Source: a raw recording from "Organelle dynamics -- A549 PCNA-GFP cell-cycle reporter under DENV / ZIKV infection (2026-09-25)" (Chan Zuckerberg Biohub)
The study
Live A549 human lung adenocarcinoma cells, endogenously tagged with PCNA-GFP, were left uninfected (well C2) or infected with dengue (C3) or Zika virus (C4), both at MOI 5, with 33 fields per condition. They were imaged in 3D on the mantis correlative label-free and light-sheet microscope.

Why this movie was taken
It is one field of the dengue well in a collection on organelle and cell-cycle dynamics under infection; nobody chose it for what it shows, and it may be uneventful. Left: PCNA-GFP in white, a reporter of S-phase DNA replication foci. Right: label-free phase of the same field, one plane. No channel reports which cells are infected. 91 frames, 30 min apart, from 3 h to 48 h after infection; virus was added before filming began. 0.227 µm per pixel. Fluorescence is a projection that may not span the cells' whole depth, shown at fixed contrast with gamma 0.55; the brightest parts can saturate. Bleaching, drift and focus are uncorrected. Fields of one well can overlap, so they are not independent replicates.

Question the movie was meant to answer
How, if at all, do PCNA-GFP signal, cell-cycle behaviour and cell appearance change over time in a culture exposed to dengue virus, compared with uninfected and Zika-infected wells?

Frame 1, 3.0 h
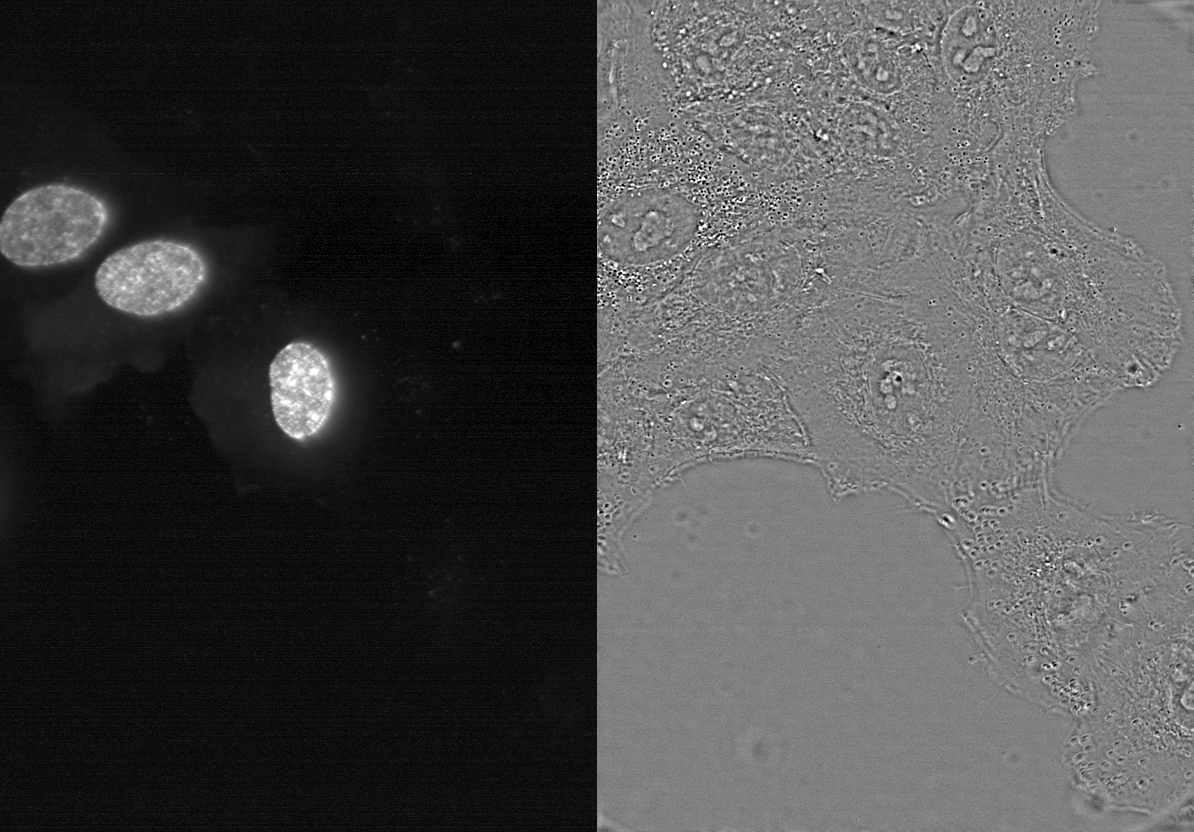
These A549 cells are lung adenocarcinoma epithelial cells growing as a spread, adherent sheet with open edges. PCNA is the ring-shaped clamp that holds DNA polymerases on the template. During S phase it gathers at replication sites, and in other work its pattern shifts from many fine foci early, to the nuclear and nucleolar edges, to fewer, larger foci late; outside S phase it is more diffuse. Dengue is an RNA virus that replicates on ER membranes in the cytoplasm, so any effect on PCNA would probably come indirectly, through stress, host-cell signalling or arrest. The movie asks whether cycling and cell appearance change as infection proceeds.

At 3 h the sheet looks healthy: cells are flat, with intact nuclei, distinct nucleoli and many cytoplasmic granules, probably lipid droplets or vesicles. Three nuclei carry strong PCNA-GFP, and their textured signal suggests active replication. Two have fine grains and a bright rim, consistent with early to mid S phase. The third is smaller and brighter, with coarser patches among fine grains; projection through a compact nucleus could add to these, so they do not by themselves place it later in S. About ten other nuclei seen in phase show little or no PCNA-GFP, so they may be in G1, quiescent or not expressing the tag. Infection is probably still at entry or first translation, and nothing here identifies infected cells.

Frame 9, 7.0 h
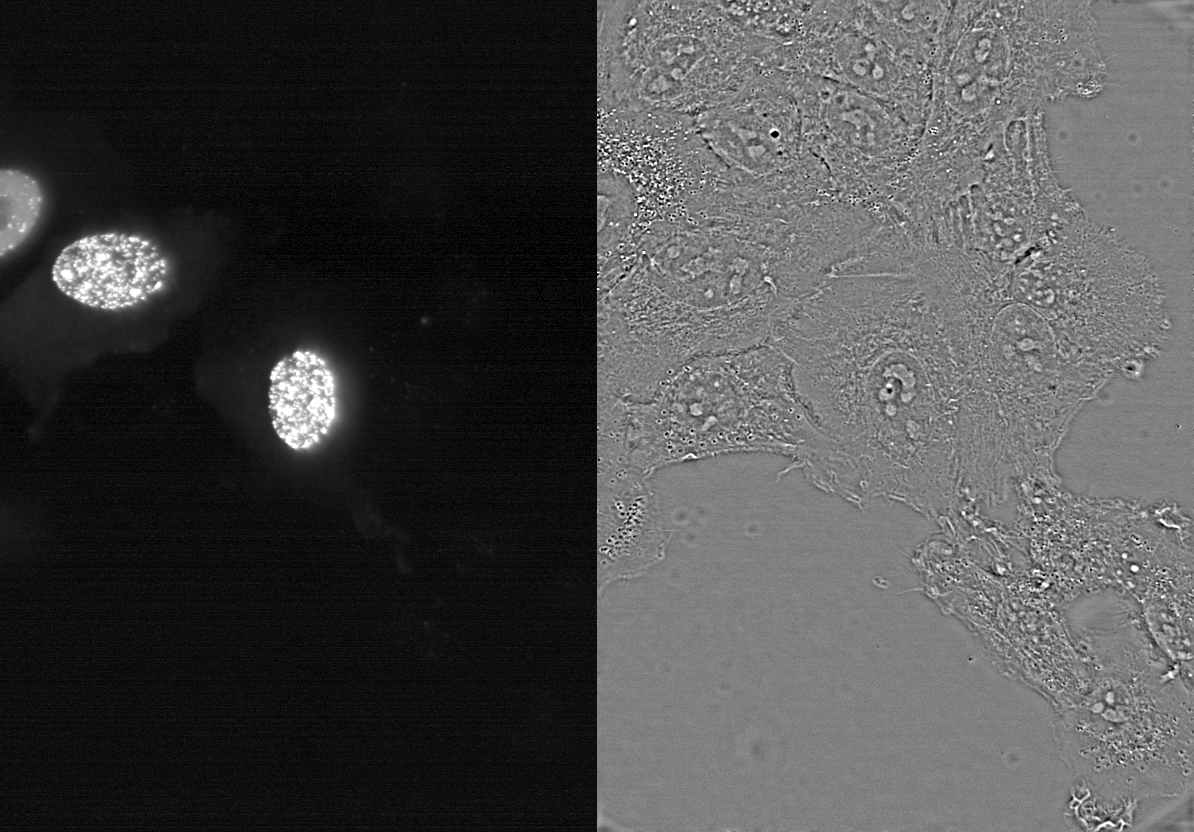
The three PCNA-positive cells keep moving through S phase, so early dengue exposure has not visibly stalled replication here. Their PCNA pattern stays fine and changes slowly until about 5.5 h, then gathers into fewer, larger, brighter foci, probably as clamps shift to clustered, late-replicating heterochromatin. The leftmost nucleus goes furthest: by 7 h it has lost most foci and PCNA is largely diffuse, suggesting clamps are being unloaded as it nears G2. Focus could alter sharpness but would hardly produce that sequence.

Three PCNA-dark cells divide in quick succession. At the sheet's lower edge two neighbours round up on retraction fibres, each with a bar resembling a metaphase plate, at 5.5 and 6.5 h. The first is two flattening bodies with a seam by 6 h, and the second is flat again by 7 h. A third, higher along the right edge, contracts into a spindle shape at 6 h, is two blebbing bodies by 6.5 h and has spread by 7 h. Anaphase itself falls between frames. None shows PCNA-GFP, so at least some dark cells are cycling and probably lack detectable tag.

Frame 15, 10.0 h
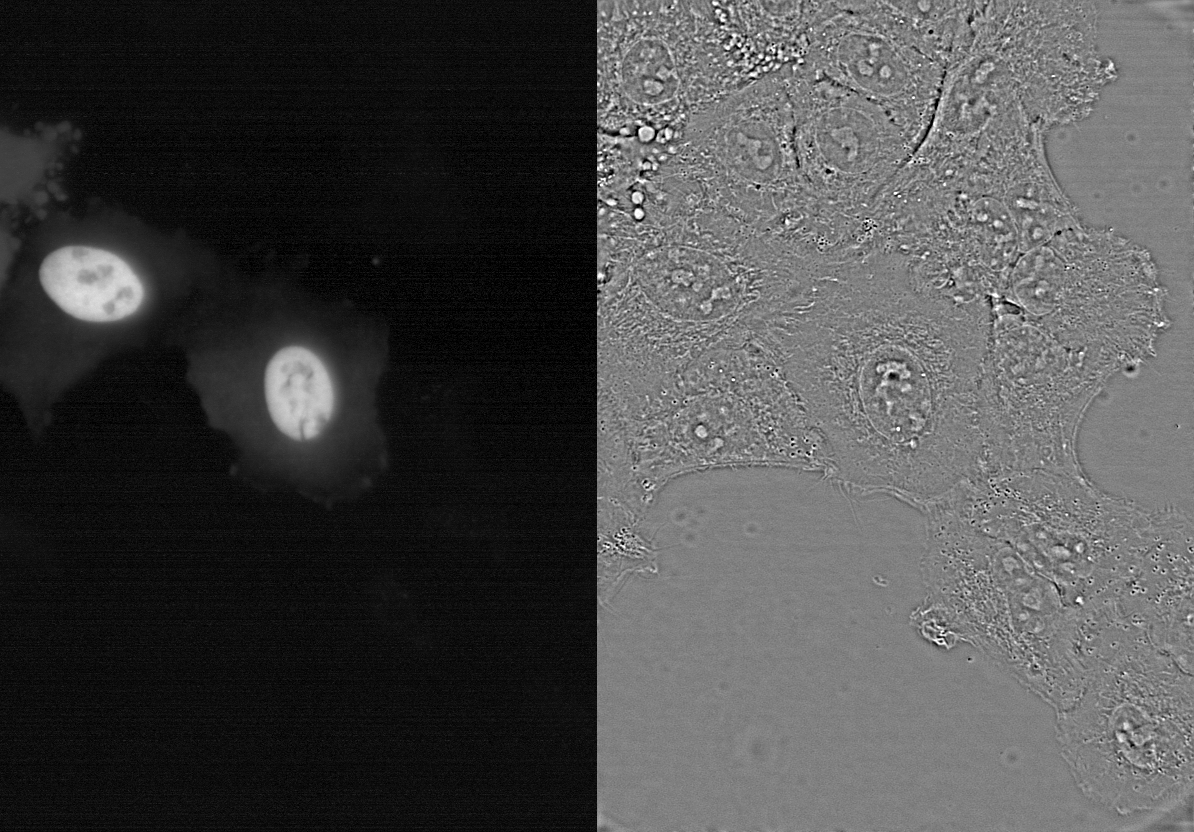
The two PCNA-positive cells in full view finish replicating and enter G2, so S phase still completes after dengue exposure. Their foci are large and sparse at 7.5 h. The upper nucleus clears almost all of them by 8 h and the lower by 8.5 h, leaving diffuse PCNA-GFP that outlines dark nucleoli. This fast switch probably reflects unloading of clamps from finished DNA into a mobile nuclear pool, with the protein retained. In the lower cell that pool then begins to shift: nuclear PCNA-GFP falls by about a quarter between 9 and 10 h while the surrounding cytoplasm brightens, before the cell visibly rounds. Some protein is probably already leaving the nucleus as mitosis nears, though a change in cell thickness could contribute.

The leftmost cell, first to leave S phase, apparently enters mitosis about two hours after its last foci fade. By 9.5 h its PCNA-GFP is dimmer and fills an angular cell body, as expected once the nuclear envelope opens. At 10 h it blebs at its margin, probably during anaphase or cytokinesis, though its position at the field edge leaves death possible. A PCNA-dark cell near the sheet's right edge rounds up at 8.5 h, then blebs and reflattens, suggesting another division. There is no sign of arrest here.

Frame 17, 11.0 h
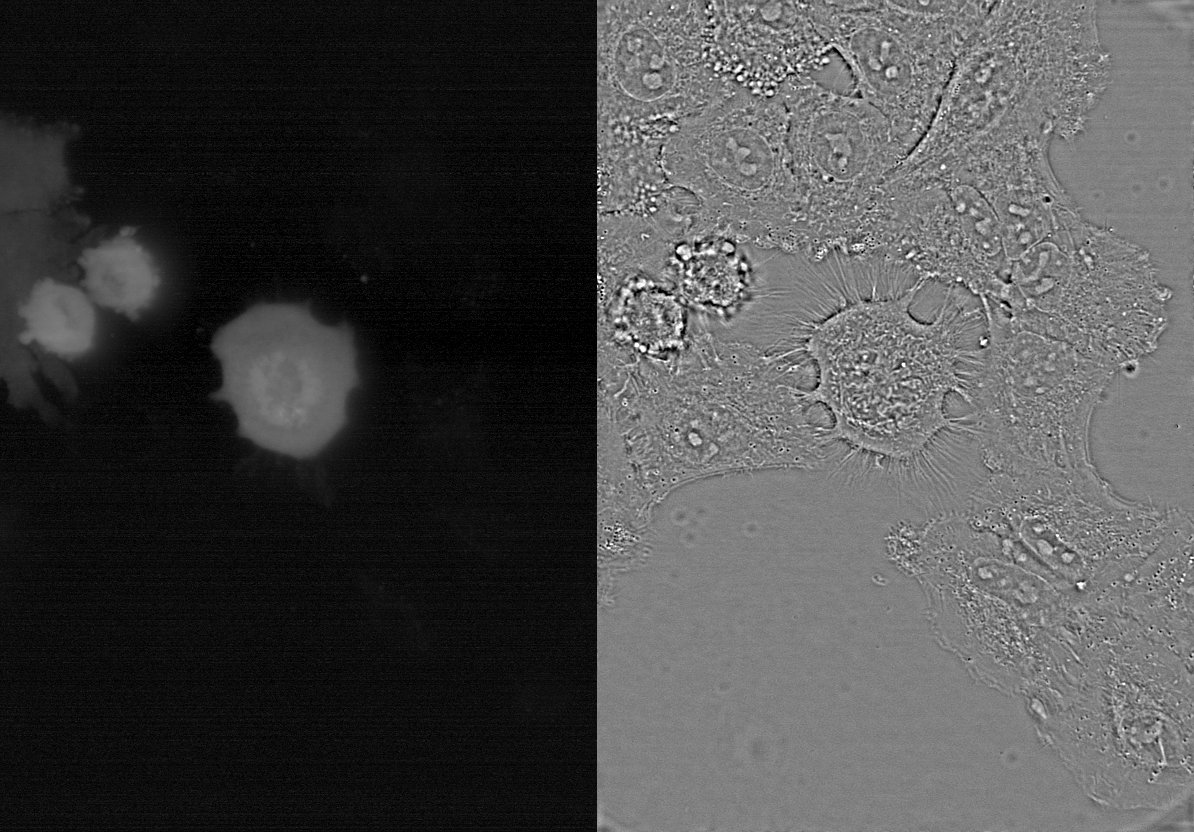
Both remaining PCNA-positive cells leave G2 and enter mitosis, 2 to 2.5 hours after their last replication foci cleared. By 10.5 h the upper cell's nuclear envelope has opened: PCNA-GFP, mostly nuclear at 10 h, fills a contracting cell held by retraction fibres. By 11 h it has split into two round, blebbing daughters, so mitosis moved quickly. PCNA-GFP is still spread throughout each, so nuclear re-import has not visibly concentrated it. The lower cell follows more gradually: the shift of PCNA-GFP from nucleus to cytoplasm continues at 10.5 h, and at 11 h it is rounding with PCNA throughout. The faint ring around a darker centre may reflect PCNA displaced by condensed chromosomes in prometaphase. Nuclear dimming probably reflects dilution into the whole cell more than loss of protein.

The leftmost cell now appears as two flattening bodies separated by a thin dark seam, favouring completed division over the death considered earlier. Thus at this stage neither G2 nor mitotic entry is visibly blocked, although these cells' infection status is unknown.

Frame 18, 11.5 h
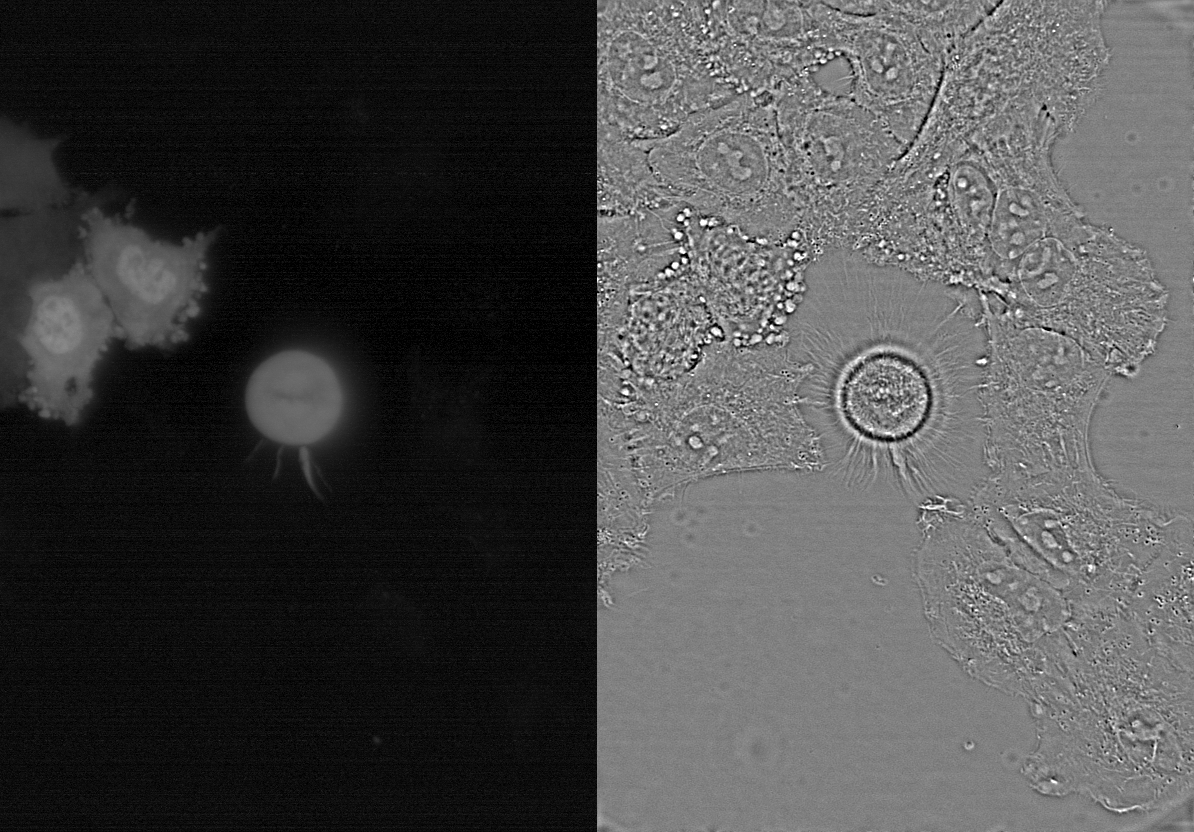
The lower PCNA-positive cell reaches metaphase while the upper cell's two daughters leave mitosis and rebuild their nuclei. The lower cell has contracted into a sphere, as expected from cortical tension and osmotic swelling, held by radial retraction fibres. PCNA-GFP fills it except for a thin dark bar across the middle, probably the edge-on metaphase plate, where packed chromosomes exclude the mobile protein. This supports the earlier prometaphase reading: its chromosomes have apparently aligned within about half an hour. A few thicker tethers carry PCNA-GFP, so they still contain cytoplasm.

In each daughter, PCNA-GFP is now brighter in a defined nucleus than in the cytoplasm, so the envelope has resealed enough for import to begin. Considerable cytoplasmic signal shows that import is incomplete. The dark nuclear patches are probably reforming nucleoli or chromatin still decondensing, and the pattern does not indicate replication. Both daughters are respreading, with blebs now along their margins. Mitotic exit thus proceeds without visible delay.

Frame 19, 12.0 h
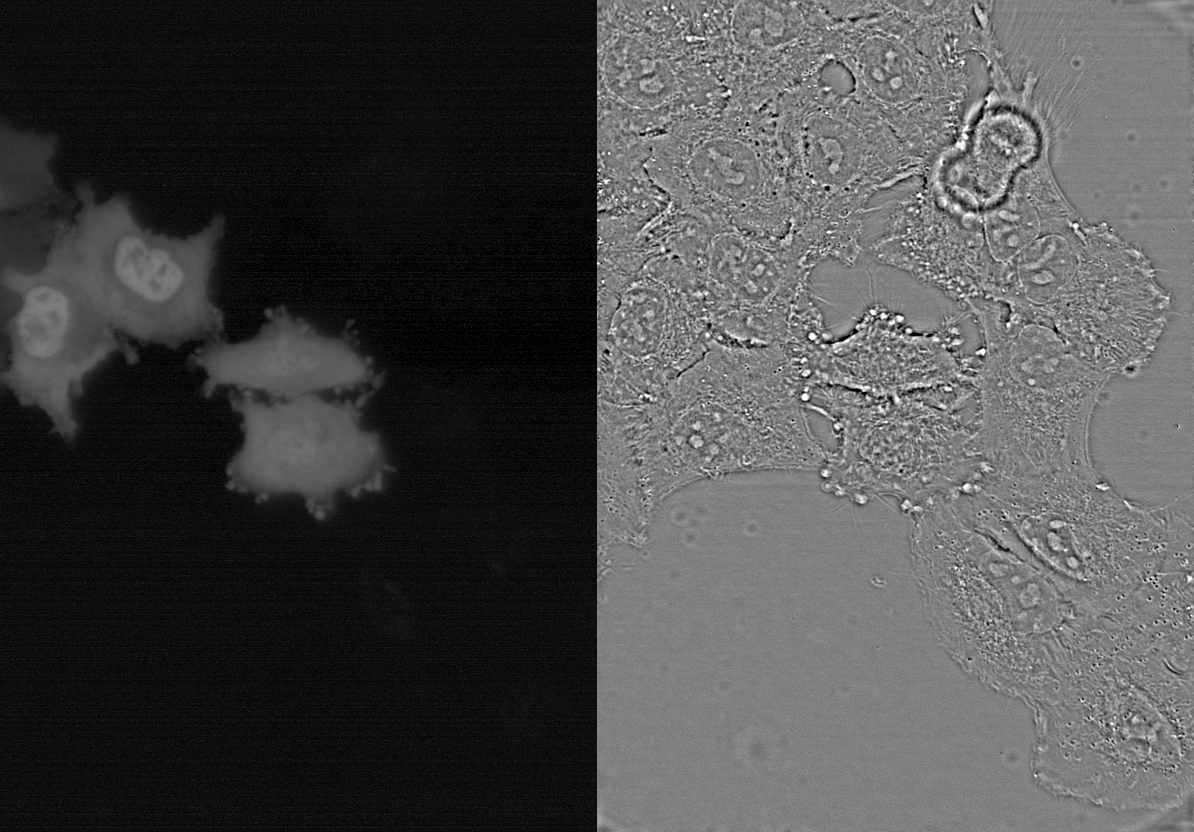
The lower PCNA-positive cell goes from metaphase to two daughters within this half-hour, so it satisfied the spindle checkpoint and divided promptly. The daughters lie on either side of the former plate, as expected when chromosomes separate perpendicular to it, and a narrow gap with a possible remaining bridge marks the cleavage site. Both are already respreading, with blebs along their outer margins. PCNA-GFP still fills them, with only a faint central mottling, so nuclear import has barely begun.

The older daughter pair is about an hour ahead: PCNA-GFP now stands out in sharply bounded nuclei with dark, probably nucleolar, patches, while their margins have largely stopped blebbing. Without replication foci, this fits early G1.

Near the sheet's upper right edge, a PCNA-dark cell has rounded into two joined lobes with retraction fibres, probably late anaphase or cytokinesis. Division thus continues in tagged and dark cells alike nearly 12 h into exposure.

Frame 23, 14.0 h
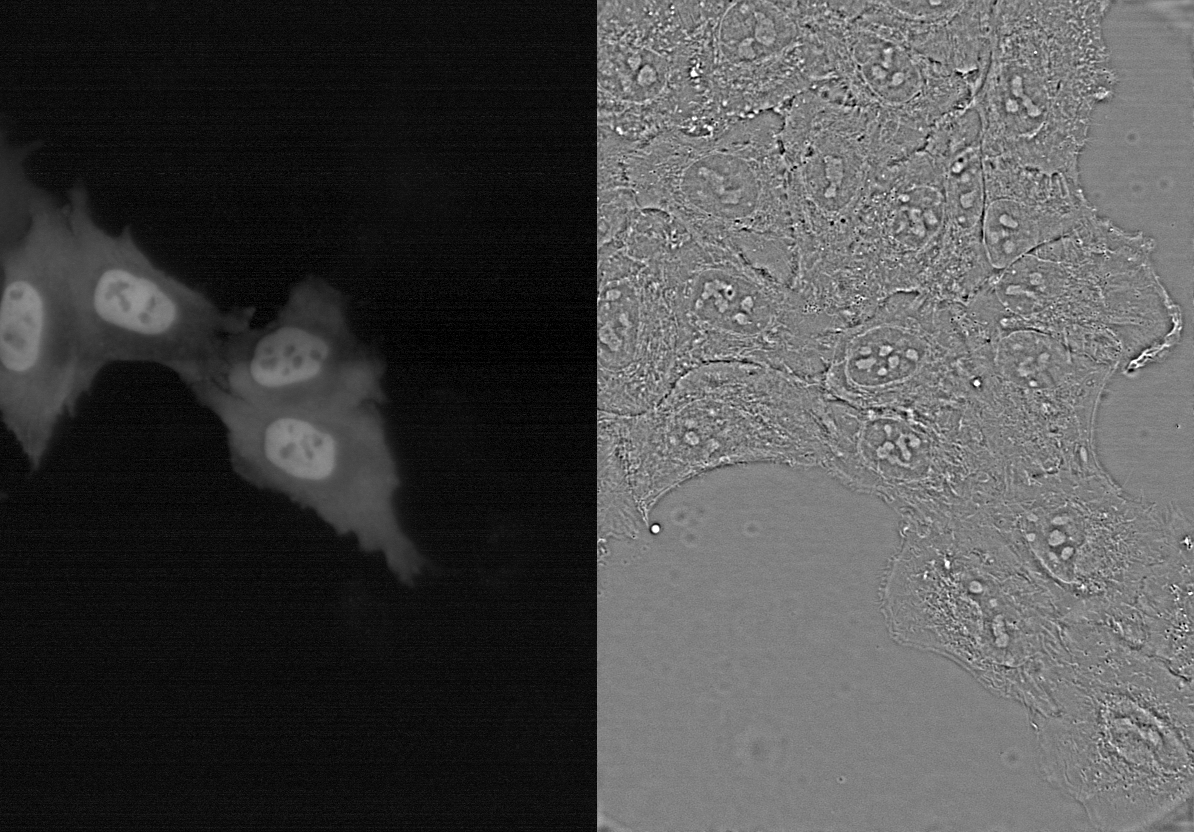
The lower pair of daughters leaves mitosis and settles into early G1. At 12.5 h PCNA-GFP only faintly outlines their nuclei; by 13 h both are sharply bounded, and they keep brightening to 14 h as import through the resealed envelope continues. The upper sister's nuclear signal lags, then nearly catches up, perhaps because it imports more slowly or flattens unevenly. The dark patches in these nuclei match distinct nucleoli in phase, so the older pair's patches were probably nucleoli too, rather than uncondensed chromatin remnants. None of the four daughters in clear view shows replication foci.

Blebbing gives way to spreading: the sisters flatten, close the gap left beside them in the sheet by about 13 h, and the lower one extends a tapered process along its neighbours. The PCNA-dark dividing cell has also flattened by 12.5 h, apparently into two daughters. Recovery from division therefore looks normal here, with no visible cytopathic change by 14 h.

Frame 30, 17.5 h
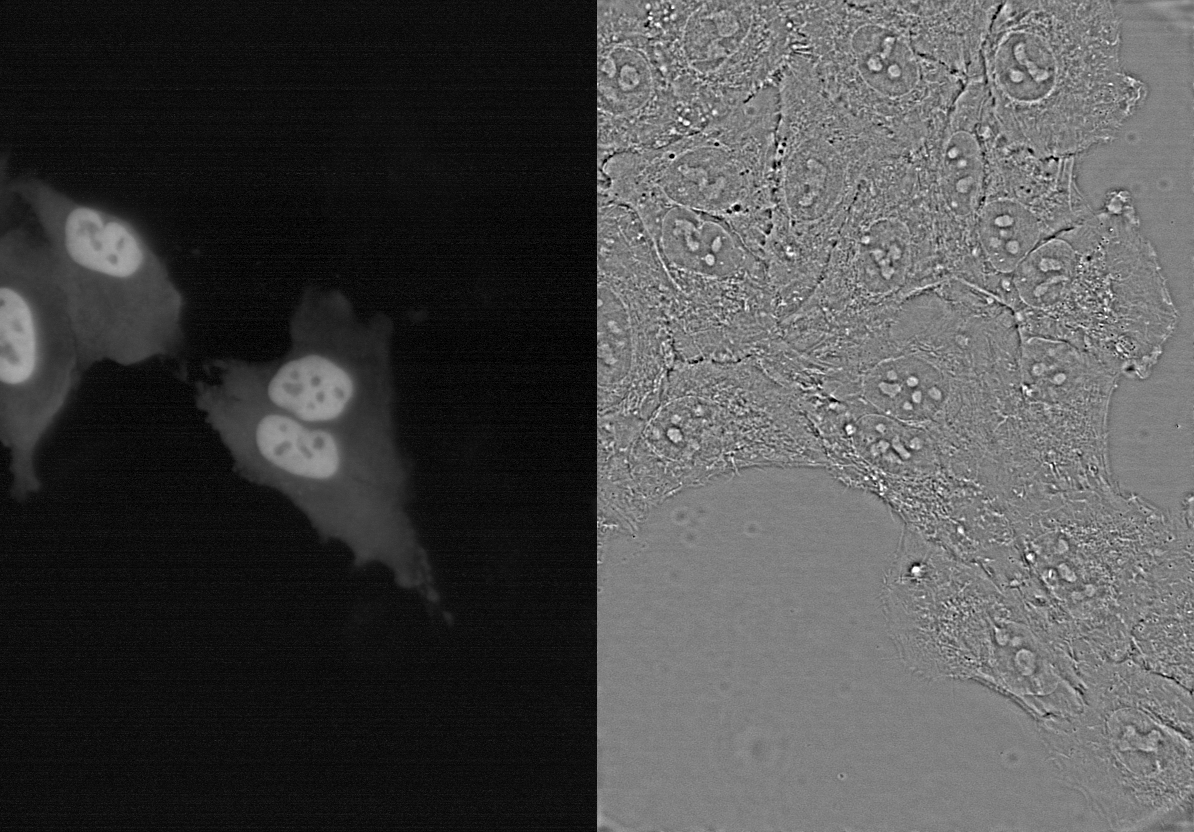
The four PCNA-positive daughters progress through G1 without starting S phase, now about 5.5 to 6.5 hours after division. PCNA-GFP keeps rising in their nuclei while the cytoplasm dims, pointing mainly to continued import, although new synthesis ahead of replication could add to it. The nuclear signal stays even around dark nucleoli, with no foci, so clamps are not visibly gathering at replication sites. This interval is compatible with ordinary G1 and does not indicate arrest.

The lower sisters' nuclei enlarge slightly and move together, nearly touching from 16 h. Nuclei of sister cells can return toward their shared border, but no clear border is visible between these, so furrow regression or cell overlap is also possible; completed abscission was never shown. The upper-pair daughter beside them pulls away, thinning their contact, and its nucleus becomes notched, probably by cytoskeletal forces during migration.

The PCNA-dark cells stay flat, with no clear mitosis, death or cytopathic change.

